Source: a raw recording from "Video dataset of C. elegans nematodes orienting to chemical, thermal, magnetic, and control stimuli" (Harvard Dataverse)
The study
The authors film groups of wild-type worms on agar in chemical, thermal, magnetic and control conditions, and track the animals' positions to compare their migration strategies.

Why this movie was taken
It is experiment 8 of the sham-current control for the magnetic assay, one of many recordings. Coils carry the current used for a 0.65 gauss field but run antiparallel, giving no net field, only any heat or electrical disturbance. Nominally 20-30 wild-type (N2) day-1 adults were placed in a droplet at the centre of a 10 cm agar square; they can crawl away only once it is absorbed (time not recorded). Single USB-microscope view, no fluorescent marker: worms are small bright curves, merge when clumped, and may leave or re-enter. Only the central ~36 mm is seen (about 56 µm/pixel, inferred). 360 frames, 5 s apart, about 30 min (inferred; no timestamps). Body undulations are not resolved. Image rotation is unknown. Background subtraction and dimming leave dark halos around clumps and dim worms that stay put. Fixed lines, scratches, dots or crosses are taken to be plate features, reflections or pen marks.

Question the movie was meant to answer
How do worms move and distribute over time, and in which directions if any, when the coils carry current but produce no net field?

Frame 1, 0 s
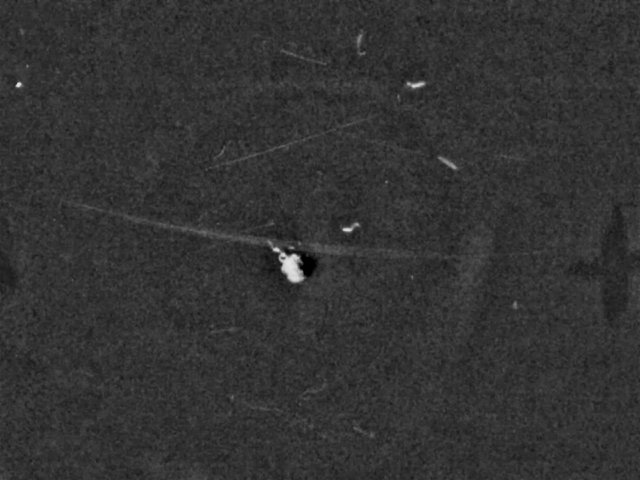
The system is a group of young adult *C. elegans* hermaphrodites, each about a millimetre long, choosing where to go on open agar. Motor neurons alternately excite dorsal and ventral body-wall muscle, and the resulting bends push the worm forward against the grip of the surface film. Head sensory neurons bias when it reverses, turns or steers. In other work, worms taken off food first search locally with many turns, then make longer runs. The AFD neurons sense temperature, and they were also reported to sense magnetic fields (PMC4525075), a claim that a later replication did not support (PMC9985618). Here the antiparallel coils should cancel the field, so any directional bias would have to come from heat, electrical disturbance, the plate or chance.

Most of the group is still at the release site, packed into a mass about 2 mm across in which individuals cannot be counted. Surface tension of the remaining liquid probably holds them together, though the droplet itself cannot be seen. At its edge, a ring and a thin projection suggest one or two worms coiling or working free. One worm with a clear body bend lies about 4 mm away, and two more lie roughly 12 and 13 mm out, so a few animals have probably already escaped. A straight, unbent object about 10 mm out is worm-sized but may be a plate mark. The three worms lie on the same side, but a single frame shows neither heading nor preference.

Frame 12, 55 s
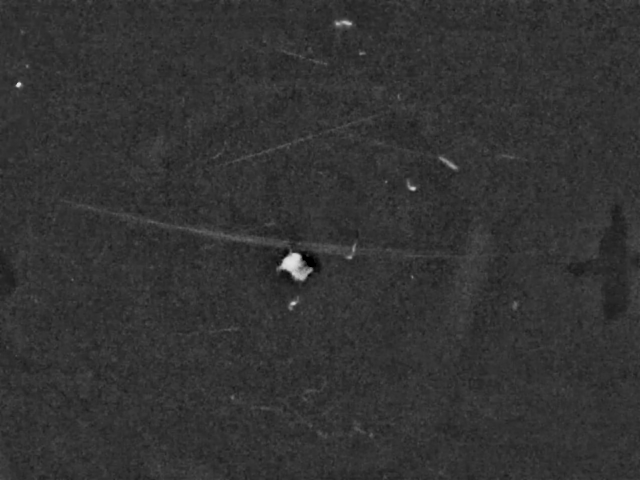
The free worms are crawling at normal pace but turning often, which fits off-food local search better than a shared heading. The worm that began about 12 mm out steps sideways, then curves back to within about 8 mm of the release site, netting close to 0.1 mm/s. The nearer worm rebends repeatedly yet shifts little more than 1 mm, probably through reversals and turns driven by command interneurons such as AVA, though head and tail cannot be told apart. The faint worm farther out crosses the edge of view by 20 s, and the same animal or another is back there at 25 s, then works slowly inward. The straight object about 10 mm out neither moves nor bends, so it is probably a plate mark.

The mass stays largely intact, so capillary film or tangling probably still holds most worms. A body near where the ring was lies detached beside the mass at 20–40 s, then is back in contact at 45 s and absorbed by 50 s. Another worm pulls free on the side opposite the earlier escapees by 55 s. The earlier one-sided scatter therefore does not yet suggest directed migration.

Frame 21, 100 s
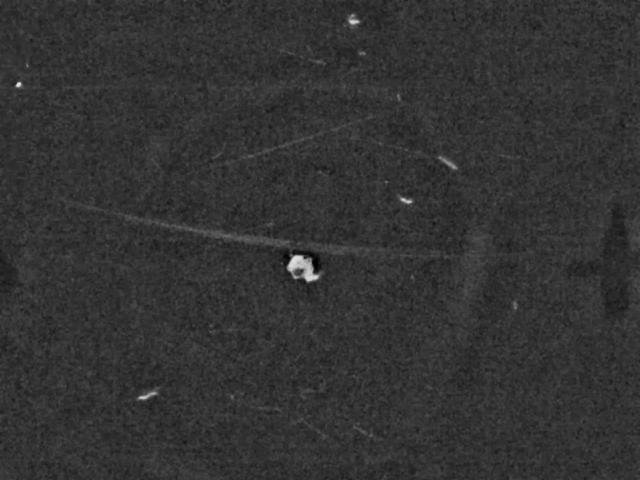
Locomotion is now splitting by individual. The worm that left the mass on the side opposite the earlier escapees makes a sustained, nearly straight run, speeding from about 0.1 to 0.2–0.3 mm/s and ending about 11 mm from the release site. Such runs need reversals suppressed while forward command neurons such as AVB and PVC probably keep the undulation going.

The nearest free worm instead crawls back and rejoins the mass by 70 s, so leaving is reversible. Capillary attraction, contact or chance could explain the return. Another worm reaches the straight object, then turns back about 3 mm and slows. Nose touch through ASH could trigger that retreat, but the timing alone cannot show it. The object's unchanged shape and position strengthen the case for a plate mark. The far worm lingers near the edge, rebending.

The mass loses no visible worm, yet its members writhe, extending and withdrawing ends and opening a central gap by 100 s. One straight run among divergent paths gives no evidence of a shared heading.

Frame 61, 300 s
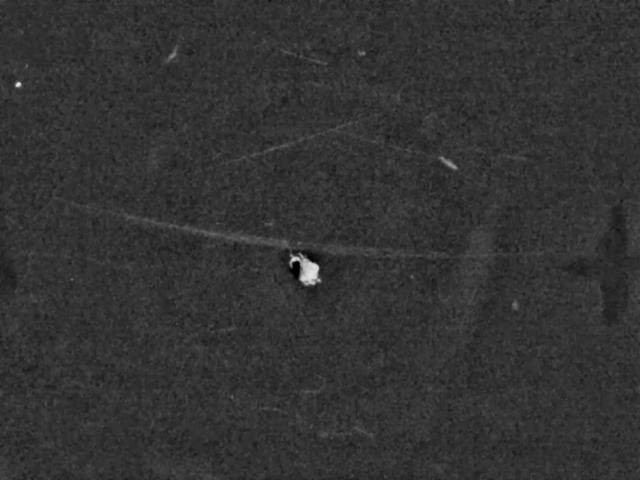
The open agar empties as the early escapees take separate routes: two crawl out of view, while a third comes all the way back to the group. The long runner makes a short zigzag at 105–120 s, then continues outward at about 0.2 mm/s and crosses the edge of view by 165 s. The far worm has already crossed the edge by 120 s.

The worm that had slowed near the straight mark speeds off at 0.2–0.4 mm/s, reaches nearly 11 mm from the release site at 120 s, and then curves round in one continuous sweep. It passes 7 mm at 150 s and 3 mm at 180 s, and touches the mass at 195 s after crawling about 19 mm, with no pause longer than a bend. Gradual steering, plus one sharper turn near 165 s, would produce this path. Whether the return was chance or followed a chemical cue from the group cannot be told from one track. By 200 s no worm is free in view.

A worm seen entering across the edge at 285 s lies about 14 mm out at 300 s, so it came from outside the view and was not freshly released.

The mass closes its central gap, narrows into two lobes, then loosens into looping bodies by 300 s. Its worms are active, so residual liquid or entanglement probably limits dispersal more than lack of movement. The dissimilar routes still show no common heading.

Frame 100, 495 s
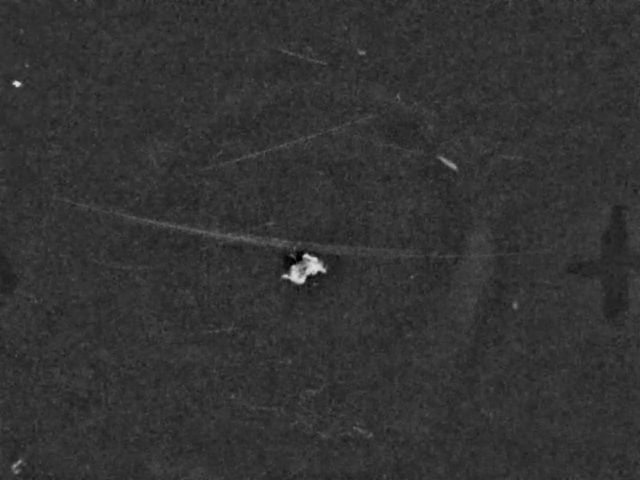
The group keeps losing and regaining members at the release site, so dispersal remains slow and reversible. A looped worm at the mass's edge straightens outward by 400 s, is detached by 410 s and lies about 3 mm away at 420–440 s. It then changes posture repeatedly while shifting less than 1 mm, curls at 455 s, drifts back in and is in contact with the mass again by about 480 s, rejoining on the side it left. Frequent reversals or turns keep it near enough for contact or a liquid film to recapture it.

The distant worm that had entered from outside crawls at roughly 0.15 mm/s along its path but nets only half of that, because it wanders. It curls near the edge at 330 s, possibly in an omega turn, heads back inward, then leaves across the edge by 385 s. Another moves in and out near a different edge from 470 s and lies about 20 mm out at 495 s, too far for a fresh escape.

The mass loosens to about 2.5 mm and reopens a gap, perhaps as the film holding it weakens. No common heading emerges.

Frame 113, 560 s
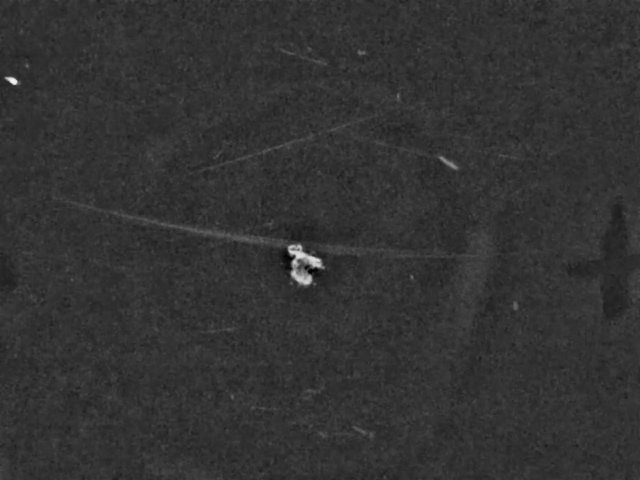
The group at the release site again releases a member and takes it back, so escape still depends on whether a worm commits to a forward run. A worm reaching out of the mass at 495 s is free by 515 s and about 2 mm from the mass's centre at 520–530 s. It turns back by 535 s and is in contact again by 540 s, a return that needs only about 0.15 mm/s. A reversal through AVA-type command neurons or a sharp turn would explain this; the film pulling it back is less likely from that distance.

The remaining worms keep looping and rearranging. A second body lies bent at or just beyond another edge of the mass at 515–530 s, then arches back into it, and the mass opens into a C with a small loop attached, suggesting weaker packing without net dispersal.

Far out, one worm exits by 510 s. A compact object near another edge swells in place until 535 s and then keeps its shape; it is brighter than isolated free worms, so a reflection or drying liquid fits better than a worm uncurling. These differing behaviours still show no shared heading.

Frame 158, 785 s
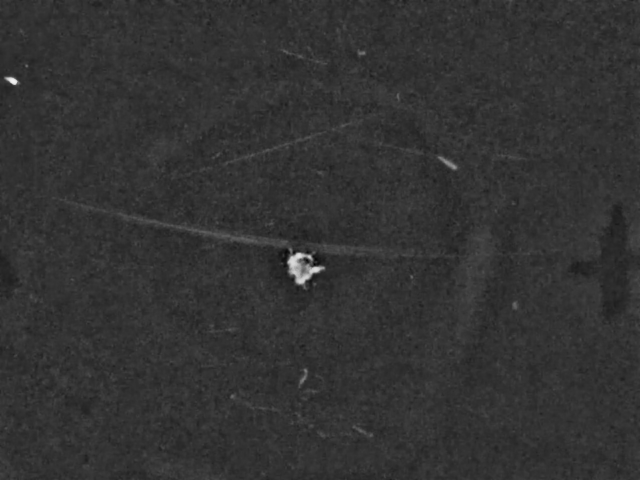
The group stays bound at the release site, and its members keep moving without getting away. The mass draws in by 600 s, sends thin body ends outward on several sides at 635–670 s, opens into a rounder cluster with small gaps at 700–740 s, then closes up with one worm still projecting. No departure is visible, so muscle activity alone is not enough to disperse the worms; entanglement or residual film probably holds them.

Traffic on the outer agar comes from beyond the view. One worm shows about 12 mm out at 610–630 s and is gone again by 635 s. Another, or the same one, appears at the nearby view edge at 660 s, wanders 10–11 mm from the mass, slips back to the edge by 710 s, and a worm re-emerges there at 725 s. It then heads inward at roughly 0.13 mm/s, ending about 6 mm from the mass. Turning during off-food search explains this without attraction to the group.

The compact edge object keeps exactly the same shape and place throughout, which a living worm would be unlikely to do, so it is probably not an animal uncurling.

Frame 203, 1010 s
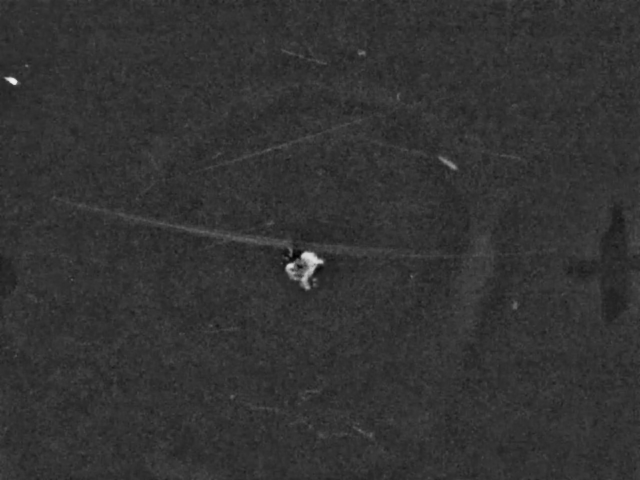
The release site lets out two worms in turn, and only one of them leaves; the other goes back. The body projecting from the mass at 785 s pulls free on that side by 810–820 s, about 2 mm from the mass's centre. It rebends and coils there for a minute without advancing, then reaches back and is on the mass again at 880 s.

Meanwhile the visitor from outside comes within about 4 mm of the mass at 800–805 s, crosses sideways without touching, loops at 7–8 mm, then makes a fast, nearly straight run at about 0.24 mm/s and leaves view by 920 s. An animal attracted to the group would be expected to continue in, so this pass gives no sign of attraction.

A thin body end reaching from the opposite side of the mass at 865–875 s becomes a freshly released worm by 880 s. It crawls off slowly at about 0.1 mm/s, shuttles between 4 and 7 mm as if reversing and turning, then accelerates to nearly 0.3 mm/s at 955–970 s. After a hesitation about 9.5 mm out, it crosses the edge of view by 1010 s.

The mass reopens into looping bodies with ends reaching out. The different routes still show no shared heading.

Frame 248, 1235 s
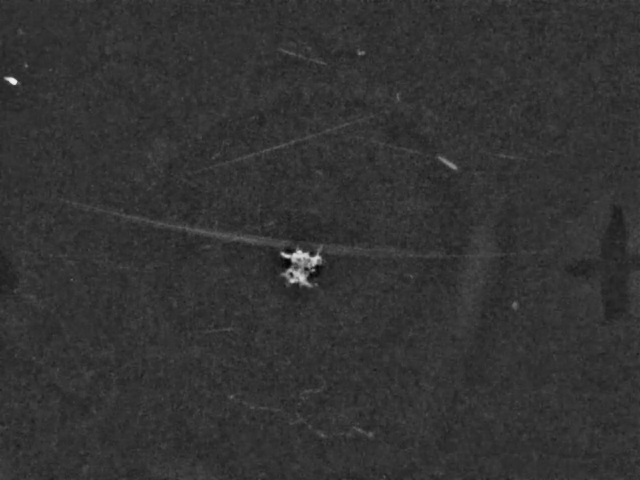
The release site lets two worms out and takes both back, so at about 20 minutes the group is exchanging members with the nearby agar more than dispersing across it. One breaks away by 1080 s, runs at about 0.25 mm/s to 5.6 mm by 1090 s, then loops about 4–6 mm from the mass. Several bodies fan out from the same side, and a second worm is free by about 1105 s, rising to 3.5 mm.

The two meet about 4 mm out at 1135–1140 s, overlap for roughly 10 s and are apart again by 1150 s, so body contact alone does not hold worms together there. One is back at the mass by 1155 s; the other lingers at 2–2.6 mm and is reattached at 1180 s. Local-search turning could loop them back into contact. Chemical attraction is also possible: N2 carries the NPR-1 variant linked to solitary feeding, yet N2 hermaphrodites are still drawn to indole ascarosides made by other worms (PMC3254649).

A worm that enters near a distant edge at 1015 s and is still there at 1050 s is probably the animal that crossed that edge about 10 s earlier. The mass ends with several body ends projecting in many directions, as if packing has loosened. Both exits lie on one side, but their return argues against a shared heading.

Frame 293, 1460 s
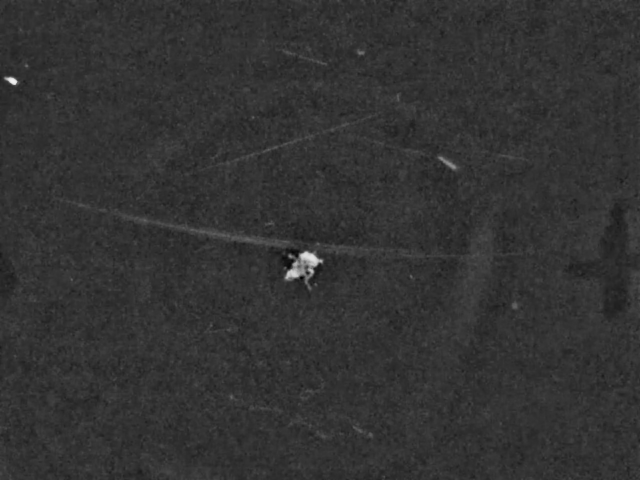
The group still holds its members at 24 minutes: a single worm gets out, crawls about halfway round the mass and is taken back. It stretches away from the mass at 1320–1330 s, lies at or just beyond the edge at 1350–1360 s, and is fully clear by 1370 s, about 2.2 mm from the centre. At roughly 0.2 mm/s it circles to the opposite side, bends tightly at 1385 s as in a sharp reorienting turn, and is back in contact by 1395 s. On that opposite side another body has reached out since about 1320 s, but it withdraws by 1370 s without detaching.

The escapee never gets more than about one body length beyond the mass's edge. Hugging the group could reflect a rim of liquid that steers it, repeated turning, or a chemical cue. In other work, worms off food often shift from local search to long runs after about 15 minutes (PMC4358340), though only about half of individuals show a clear switch (PMC12310198). Continued recapture would fit contact, film or entanglement overriding such a shift, but the time since food is unknown.

The mass tightens to about 2 mm with one body end trailing, weakening the idea of progressive loosening. A circling exit and return gives no directional bias.

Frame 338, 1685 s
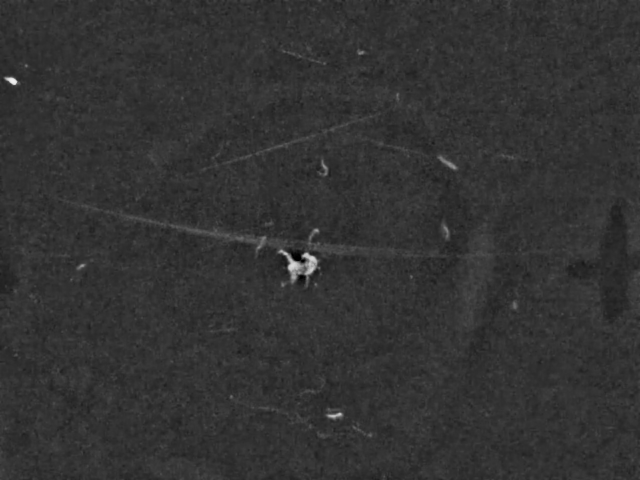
The group now releases several worms in succession: from none clearly free at 1460 s, the count in view rises to two at 1535 s, four at 1650 s and five at 1685 s, with a sixth body stretching from the mass. A worm reaching out at 1500 s is free by 1505 s, runs straight away at about 0.28 mm/s and leaves view by 1565 s. A second, projecting from the same side, is free by about 1530 s and runs at about 0.2 mm/s before slowing and curving 12–14 mm out. A third leaves at 1605 s, reaches 7.4 mm at 1640 s, then turns round and is back within 2.7 mm by 1685 s.

A worm that has lingered 2 mm away since 1550 s moves off at 1615–1625 s with another close beside it. The two separate: one runs outward to about 7 mm, while the other swings round to the far side of the mass and ends over 8 mm out. A sixth leaves on yet another side at 1670 s.

The liquid film has probably thinned enough for forward runs to beat recapture, and fewer bodies mean less entanglement. The runs are no faster than the early long run of 65–100 s, so easier release explains the change at least as well as a new search state. Most worms remain massed, so dispersal is partial. Worms now lie on nearly all sides, favouring roughly undirected departure without a net field, though numbers are small.

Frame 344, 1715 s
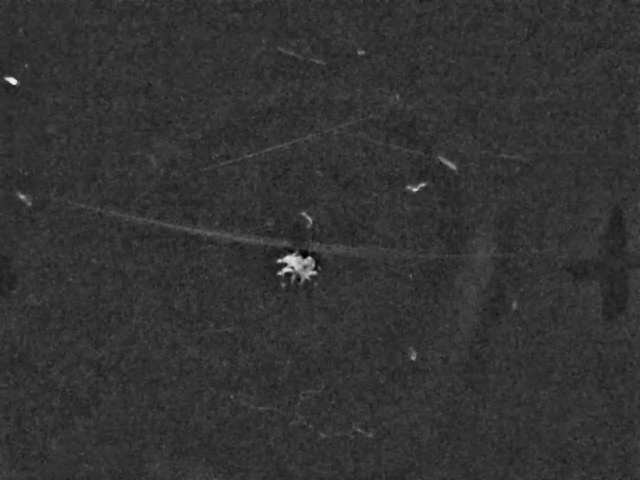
The worms that got clear of the release site are now in long, fast runs, while those near the mass can still be recaptured. Four free worms cover ground at about 0.17–0.3 mm/s, the same range as the runs made earlier by single worms; more animals are running at once, but none runs faster. One crosses out of view by 1700 s, and another runs outward to about 16 mm. A third sweeps roughly 8 mm along a smooth arc around the mass, staying about 8 mm from it, which suggests gradual steering. The fourth runs at over 0.2 mm/s, then changes course by almost 90° within 5 s beside the straight mark. Touch on the mark through ASH is possible, but spontaneous reorientation fits equally well.

The runs probably need AVA-driven reversals suppressed. They could belong to the off-food switch to longer forward bouts, but similar runs in the first minutes mean that speed and straightness alone cannot date such a switch.

Closer in, one worm drifts toward the mass and rejoins by 1705 s, while another rebends and edges out to under 3 mm. The mass keeps many bodies and sends short ends out all around, so dispersal is only partial. Diverging headings still show no common direction.

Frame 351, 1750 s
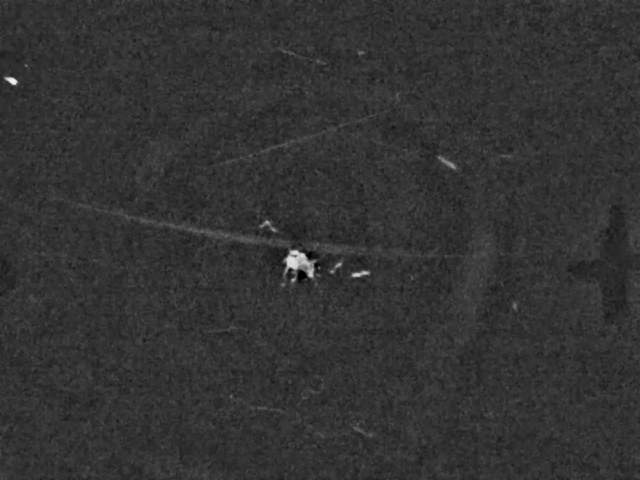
The fast runners are not all dispersing: two of them crawl back to the group from about 8 mm, at 0.2–0.3 mm/s. One makes a fairly direct approach and meets bodies reaching from the mass by 1745 s. By 1750 s a worm lies detached there, about 2 mm from the centre. It could be that visitor backing off after touch, through AVA-type command neurons, or a worm newly freed. The other shuttles out and back until 1725 s, as if reversing, then runs inward to about 3.5 mm. A long, fast run is therefore not by itself a commitment to leave.

Attraction to chemical cues from the group is possible, but two returns in local turning or chance are no proof of it. One worm does keep running outward and leaves view by 1730 s.

The nearest worm moves out to about 3.4 mm, then turns in and circles partway around the mass at 2–3 mm. The mass opens a gap on one side. Inward, outward and circling tracks coexist, so no shared compass heading emerges.

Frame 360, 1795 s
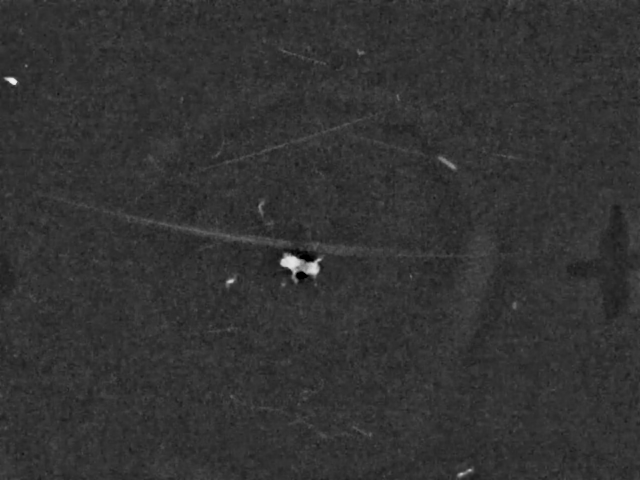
The movie ends at about 30 minutes with the group still exchanging members and most worms still massed. The inward runner meets the detached worm about 2 mm from the centre at 1755 s; by 1760 s one of the two is on the mass, and the other hovers outside until 1785 s, then is back in contact by 1790 s. On the opposite side, a second worm emerges from the mass at 1755 s beside the circling one. They touch at 1760–1765 s and are apart by 1770 s. Brief contact therefore does not bind two worms out there, which favours film or multi-body entanglement over mutual attraction in holding the mass.

Both worms shorten into tight bends by 1775–1780 s, as in reorienting turns. One then crawls outward at roughly 0.1 mm/s, while the other recurls with little progress; each ends about 4 mm out. One or more worms appear near a distant edge from 1770 s, probably from outside.

The mass is still about 1.5 by 2.4 mm, close to its starting size, so the burst of departures has removed only part of the group. Without a net field, the visible routes show no shared heading, though animals beyond view are uncounted.

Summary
Off-food adults crawl by alternating dorsal and ventral muscle contractions; command neurons set the balance of forward runs, reversals and turns. Here that behaviour competes with whatever binds worms at the release site, probably residual film or entanglement. At 0 s most worms are massed, with three free. These and a worm released at 55 s take separate routes: two leave view by 165 s, and two return, one of them from nearly 11 mm in a continuous sweep that ends on the mass at 195 s. Until about 1500 s the mass writhes, opening gaps and extending body ends, while single worms leave and mostly rejoin (480, 540, 880, 1155–1180, 1395 s); one released at 880 s does crawl out of view by 1010 s. From 1505 s several leave in succession, with five free and one stretching out at 1685 s. Two runners return by 1760 s, so dispersal stays partial. At 1795 s a compact mass close to its starting size remains, with two worms about 4 mm out and another near an edge.

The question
The movie answers it partly. With current but no net field, worms leave slowly and reversibly, mixing turning, circling, outward runs and returns, with no evident shared heading. The first scatter lies on one side (0 s), but nine later departures beyond 5 mm spread over all sides (mean vector length 0.34, p about 0.37), and inward, outward and circling tracks coexist at 1715–1750 s. A weak bias cannot be excluded, because few worms escape and animals beyond view are uncounted. In two other sham-current recordings and one field-cancelled recording, a release mass also persists for much of the half hour, so slow release is not peculiar to this plate, though those masses appear to shrink more by the end. Without a no-current control or temperature readings, the movie cannot show that current has no effect. Unknown image rotation also prevents matching routes to the coil axis.

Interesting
First, worms move vigorously yet stay massed for 30 minutes, and leavers often rejoin. Film or entanglement is my preferred cause (moderate confidence), since pairs meeting away from the mass separate within about 10 s (1135–1150 and 1760–1770 s). Attraction remains possible, given returns from nearly 11 mm (195 s) and 8 mm (1745 s), and because N2 hermaphrodites are attracted by *daf-22*-dependent indole ascarosides (PMC3254649); against it, a visitor passed 4 mm away without joining (805 s). Vary droplet volume and drying, and compare N2 with *daf-22* and *tax-4* mutants.

Second, the number of free worms rises after about 1500 s, but their speed does not: runs of 0.2–0.3 mm/s already occur at 65–160 s and 870–970 s. That favours easier release over a delayed local-to-global search switch (low confidence with one recording). Track individuals' reversal rates against time off food and time since absorption.

Third, one escapee circled half the mass at about one body length before rejoining (1370–1395 s). A rim of liquid, turning or a chemical cue could guide this (low confidence). Imaging the liquid edge with oblique light would separate a physical rim from a sensory response.

